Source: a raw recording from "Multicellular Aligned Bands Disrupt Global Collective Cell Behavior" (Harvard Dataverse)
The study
The authors confine cells to microcontact-printed circular collagen islands, nominally 400 µm across, on soft (about 20 kPa) polyacrylamide gels and image how the cells organise over days in culture. The cells are primary pig aortic valve interstitial cells (type inferred from the paper; files are unlabelled).

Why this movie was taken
It is one of several islands imaged daily with calcium depleted by 1 mM EDTA from 24 or 48 h after seeding; separate experiments filmed untreated islands. Here EDTA was present from 48 h to the end, its addition inferred to come just after frame 2, so frames 1 and 2 are before treatment. Grey is 20x phase contrast, with no fluorescent marker; single panel, 0.70 µm per pixel, field 694 µm. Four frames at one stage position: culture day 1 (0.0 h, about 24 h after seeding), day 2 (23.9 h), day 3 (47.1 h) and day 4 (70.8 h). Single cells cannot be followed between frames. Focus, contrast and position vary between visits; images are binned 2x2, background-evened and not registered, so small shifts may not be real movement.

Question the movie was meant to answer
How are the cells on a circular island arranged from day to day, before and after calcium is depleted, and does anything change?

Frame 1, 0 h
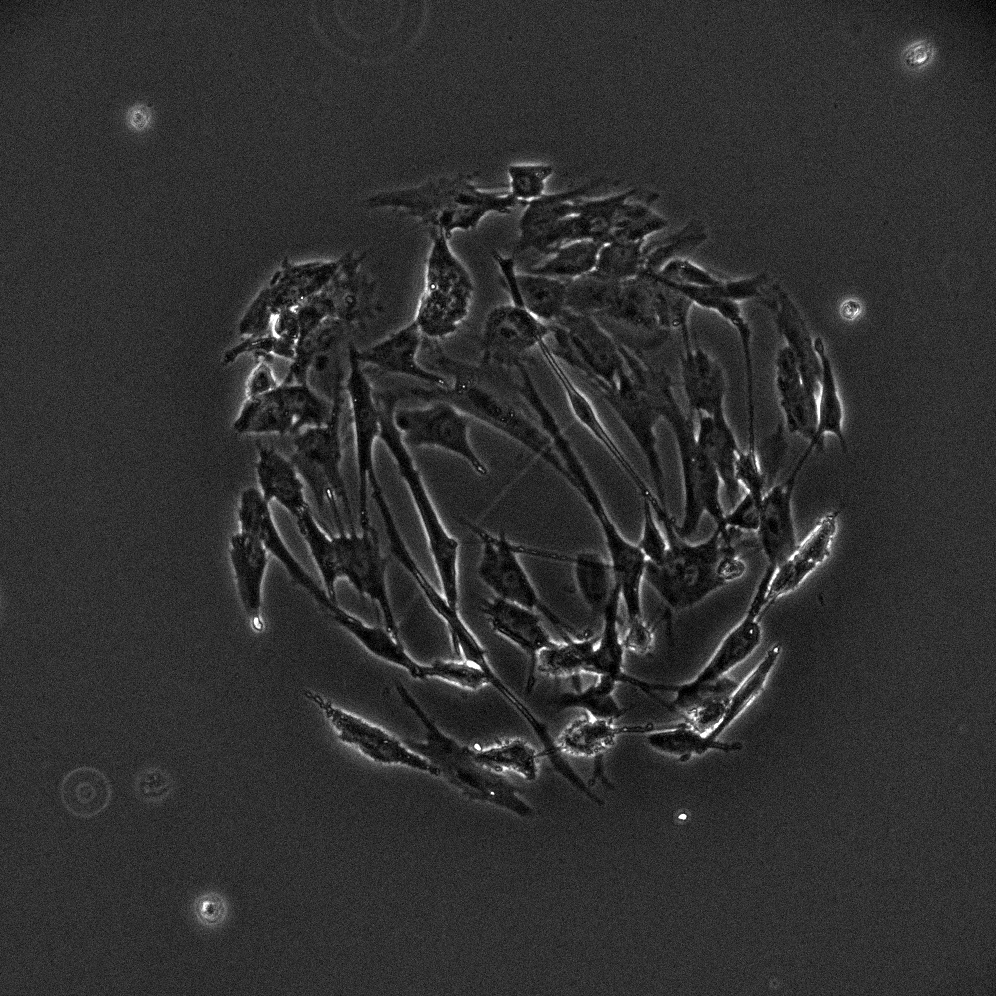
Valve interstitial cells are the fibroblast-like cells that maintain aortic valve matrix. Here they adhere through integrins to a collagen disc, while the bare polyacrylamide around it gives them almost nothing to grip; the few round bodies outside are probably unattached cells or debris. In such cells, actomyosin pulls on these adhesions, and the soft gel yields somewhat. Neighbours can also couple through cadherins, which need extracellular calcium to hold their adhesive shape. Adding EDTA later asks whether the multicellular arrangement depends on that calcium. It is not a pure cadherin test, because EDTA also binds magnesium, which integrins use, and low calcium can alter contractility.

About a day after seeding and still untreated, the cells have spread and polarised but have not formed a continuous layer. Long spindles cross the interior, many sharing one oblique direction, with bare collagen between them, while broader, flatter cells crowd the upper part. Along much of the lower and side rim, cells lie parallel to the boundary, as expected where adhesion stops at an edge. Thin processes touch neighbours, though phase contrast cannot show whether these contacts are cadherin junctions. Several lower-rim cells are thicker with ruffled or blebbing margins, so they are probably less fully spread.

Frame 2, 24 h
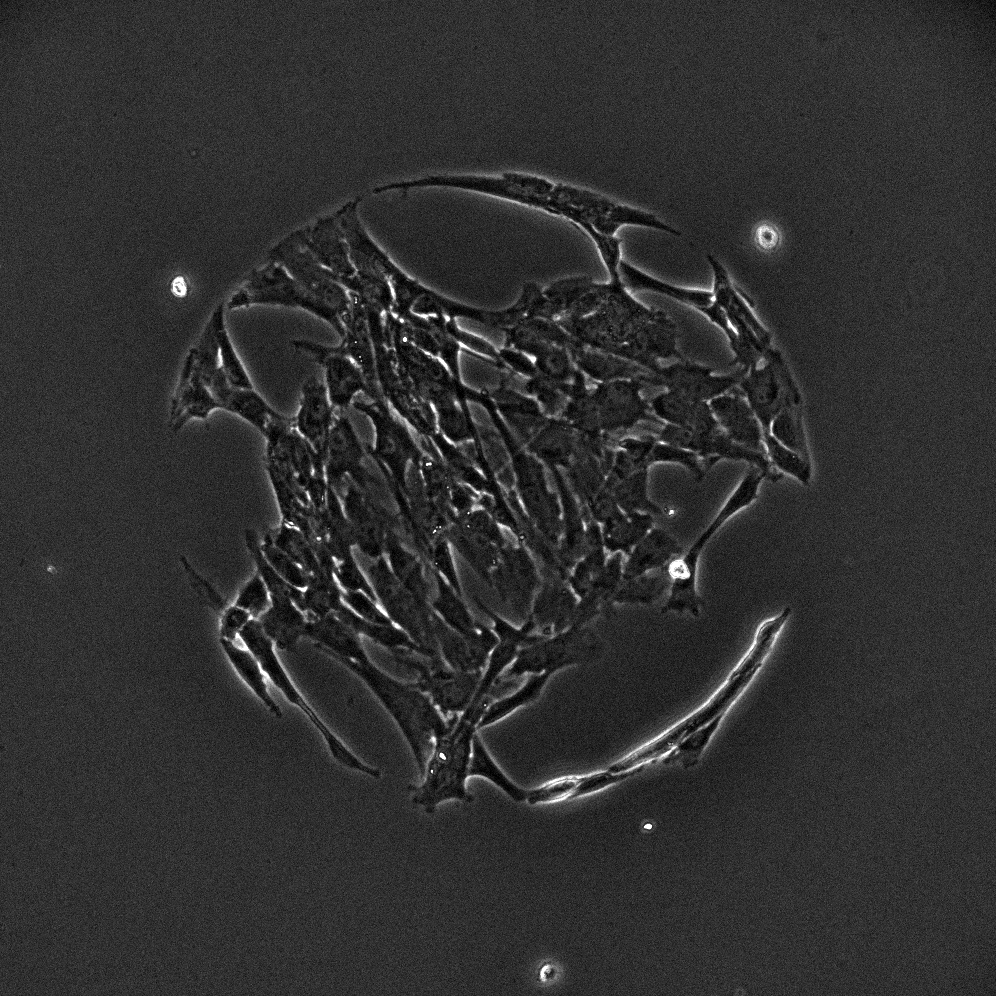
Still untreated, the valve cells have gathered from a loose network into a dense, nearly continuous sheet, probably by migration and contraction with some proliferation, since the interior appears more crowded. Most interior bare spaces have closed, and neighbours now meet along long shared borders. Elongated cells keep the oblique alignment through the centre and left, while more polygonal cells pack the upper right.

As the interior closed, the sheet drew away from parts of the rim. Large cell-free bays now lie where spread cells stood a day earlier, with smooth, inward-curving margins strung between anchored points. That shape suggests actomyosin tension pulling across cells held by a few strong adhesions, although local cell loss could also open bays. Slender cells still line the outer edge, most clearly as a long lower-right arc, so adhesive collagen probably persists there. The ruffled, blebbing lower-rim cells are no longer evident; they may have spread, moved or detached. These gaps precede EDTA, so gaps alone cannot later be attributed to calcium depletion.

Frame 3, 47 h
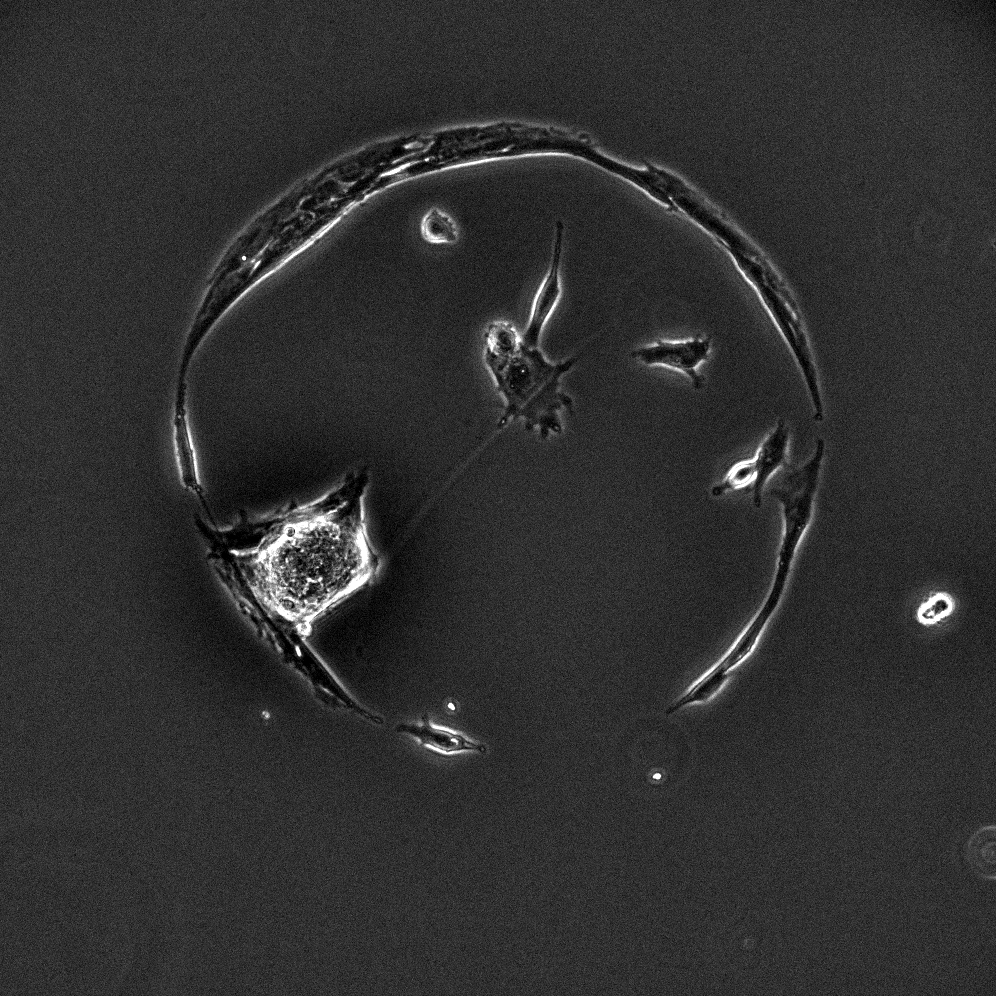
The valve cell sheet has broken up in the interval that includes EDTA addition, leaving a broken circumferential ring, one thick aggregate and a few isolated cells. Along the top, elongated cells pack into a curved band with a smooth inner edge; thinner chains follow the sides, with gaps below. The persistent rim cells support the idea that adhesive collagen remains there.

The lower-left aggregate is probably part of the old sheet, contracted into a multilayered mound roughly 110 µm across: strong phase halos indicate thickness, and concave margins between anchored corners suggest tension. Sheet tension probably overcame some matrix anchorage, although detachment may account for many missing cells.

Calcium depletion could have weakened cadherin contacts, and EDTA could also have loosened integrin adhesions; in HeLa cells EDTA slowly dismantles adhesions, and the rounding needs ROCK [PMC10165398]. Yet the compact mound shows that cohesion was not abolished. Nor did three other islands given EDTA at the same culture age collapse over this interval: all kept an interior sheet, including one with rim bays like these. EDTA alone therefore does not predict this break-up; the tension and bays already present here may have mattered, and untreated islands are still needed to establish cause.

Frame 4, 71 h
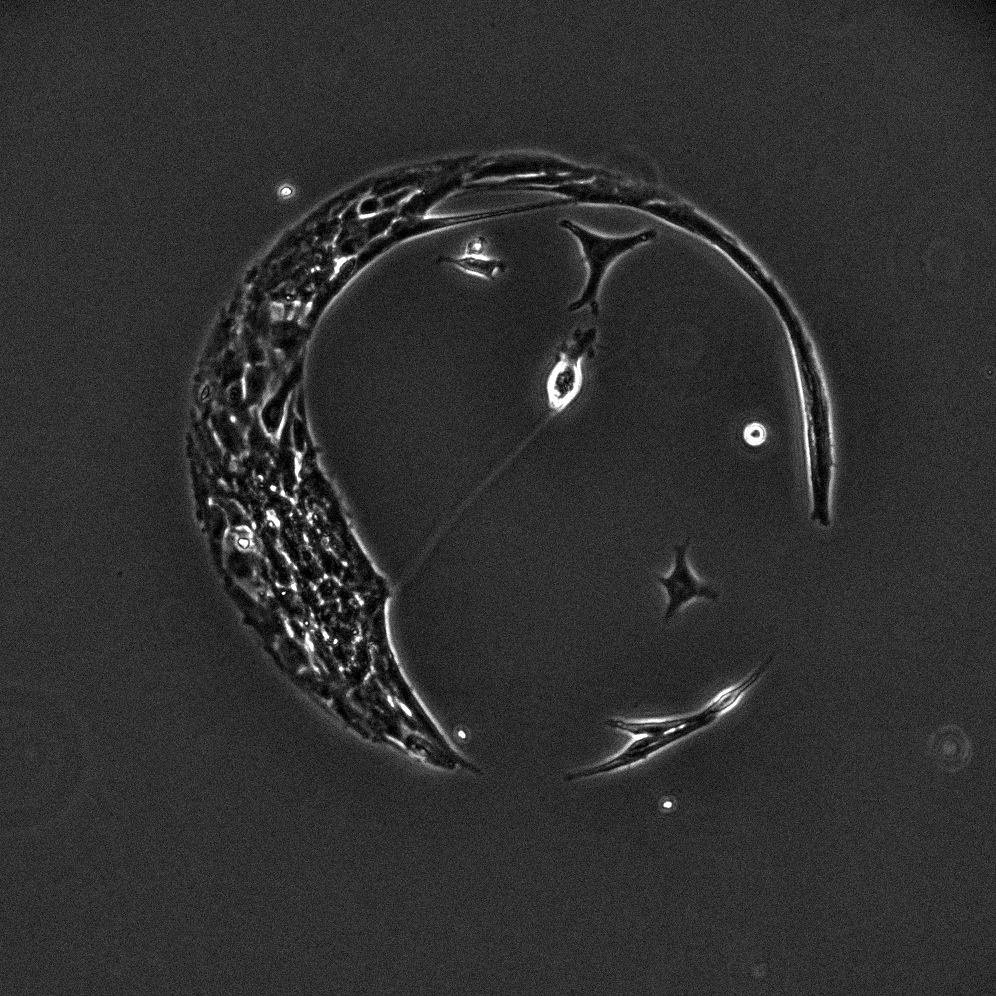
The valve cells have re-formed a broad, cohesive crescent over about a quarter of the disc while EDTA remains present. Where the halo-bright mound sat, flatter, densely packed cells now join the upper rim band to the lower-left rim, many elongated roughly along the boundary. The mound probably relaxed and respread, with cells from the rim bands and perhaps division contributing: the crescent covers about 38,000 µm², against about 6,600 µm² for the mound. Respreading would mean that integrin adhesion to collagen regained ground over contraction and cell-cell cohesion. The crescent's smooth, concave inner edge, still pinned near the mound's old inner corner, suggests that tension persists.

Elsewhere cells remain sparse: a slender band follows the upper-right rim, a few spindles span the lower right, and some isolated interior cells extend pointed processes while others stay rounded. Thus most of the disc stays uncovered despite local recovery.

This weakens the idea of lasting adhesion failure. Residual calcium or calcium-independent contacts could maintain cohesion. The mound was probably a reversible state rather than an endpoint. Sarcoma aggregates on small adhesive islands on soft gels also alternate spreading with inward retraction [PMC11285874], so such reversals need not involve EDTA; untreated valve cell islands must test that.

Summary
Valve interstitial cells on a collagen disc balance integrin anchorage, actomyosin contraction and cell-cell cohesion, and their arrangement reflects which dominates. Before EDTA, at 0 h, spread spindles crossed the disc as a loose network, many sharing an oblique direction, while others followed the rim. By 24 h they formed a dense sheet that had drawn away from parts of the rim; smooth, inward-curving bays suggest tension between anchor points.

By 47 h, after EDTA was added, the sheet was gone. Circumferential rim bands, a few interior cells and one halo-bright mound about 110 µm across remained; the mound probably formed by contraction of sheet cells, with detachment likely accounting for others. By 71 h, still in EDTA, a flatter crescent covering about a quarter of the disc occupied the mound's place and joined the upper rim band, so the mound had probably respread. Most of the disc stayed bare. Rim-aligned cells were present throughout, whereas the interior sheet did not last. Daily frames do not show how each state became the next.

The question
Partly. The daily arrangements are clear: an oblique network with rim cells (0 h), a gapped sheet (24 h), a broken rim ring plus mound (47 h), and a cohesive crescent with scattered cells (71 h). The largest change lies between 24 and 47 h, spanning EDTA addition. The oblique interior was lost and most remaining cells follow the boundary, although in the lower-left crescent those two directions nearly coincide. Causation is not answered, and collapse was not the usual response: three other islands given EDTA from 48 h kept their sheets to 71 h, one of them with rim bays throughout. Bays were already present here at 24 h, so this island may have been closer to failure. No untreated island was available, and EDTA may affect cadherins, integrins and contractility together. The 71 h crescent shows that cohesion persisted or recovered, but without a junction marker its molecular basis is unknown.

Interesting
1. At 71 h two isolated interior cells have three or four pointed, anchored processes, although others are rounded. On two islands given EDTA a day earlier, separate spindles still spread across the interior at 71 h. Interior collagen therefore probably still supports adhesion here, so its emptiness may reflect collective retraction or cell loss. Moderately sure; stain collagen and paxillin, and reseed cells on the bare area.

2. A faint straight line crosses the interior at the same angle at 0, 47 and 71 h, with a short stretch visible between cells at 24 h. At the two later times it points to the inner corner of the mound and then the crescent, and an isolated cell sits on it. It may be a substrate scratch or crease that pins tensed cells, though it did not steer the early spindles, which crossed it steeply. Fairly sure it is substrate, unsure that it pins; test with gel-surface imaging and deliberately scored islands.

3. Rim bands outlast the sheet, and the crescent joins them. Edge cells may have stronger adhesions or bear tension along the boundary, providing a base for respreading. Moderately sure of the persistence, unsure of the mechanism; combine hourly imaging of labelled cells and traction microscopy with laser cuts of the rim, with and without EDTA.

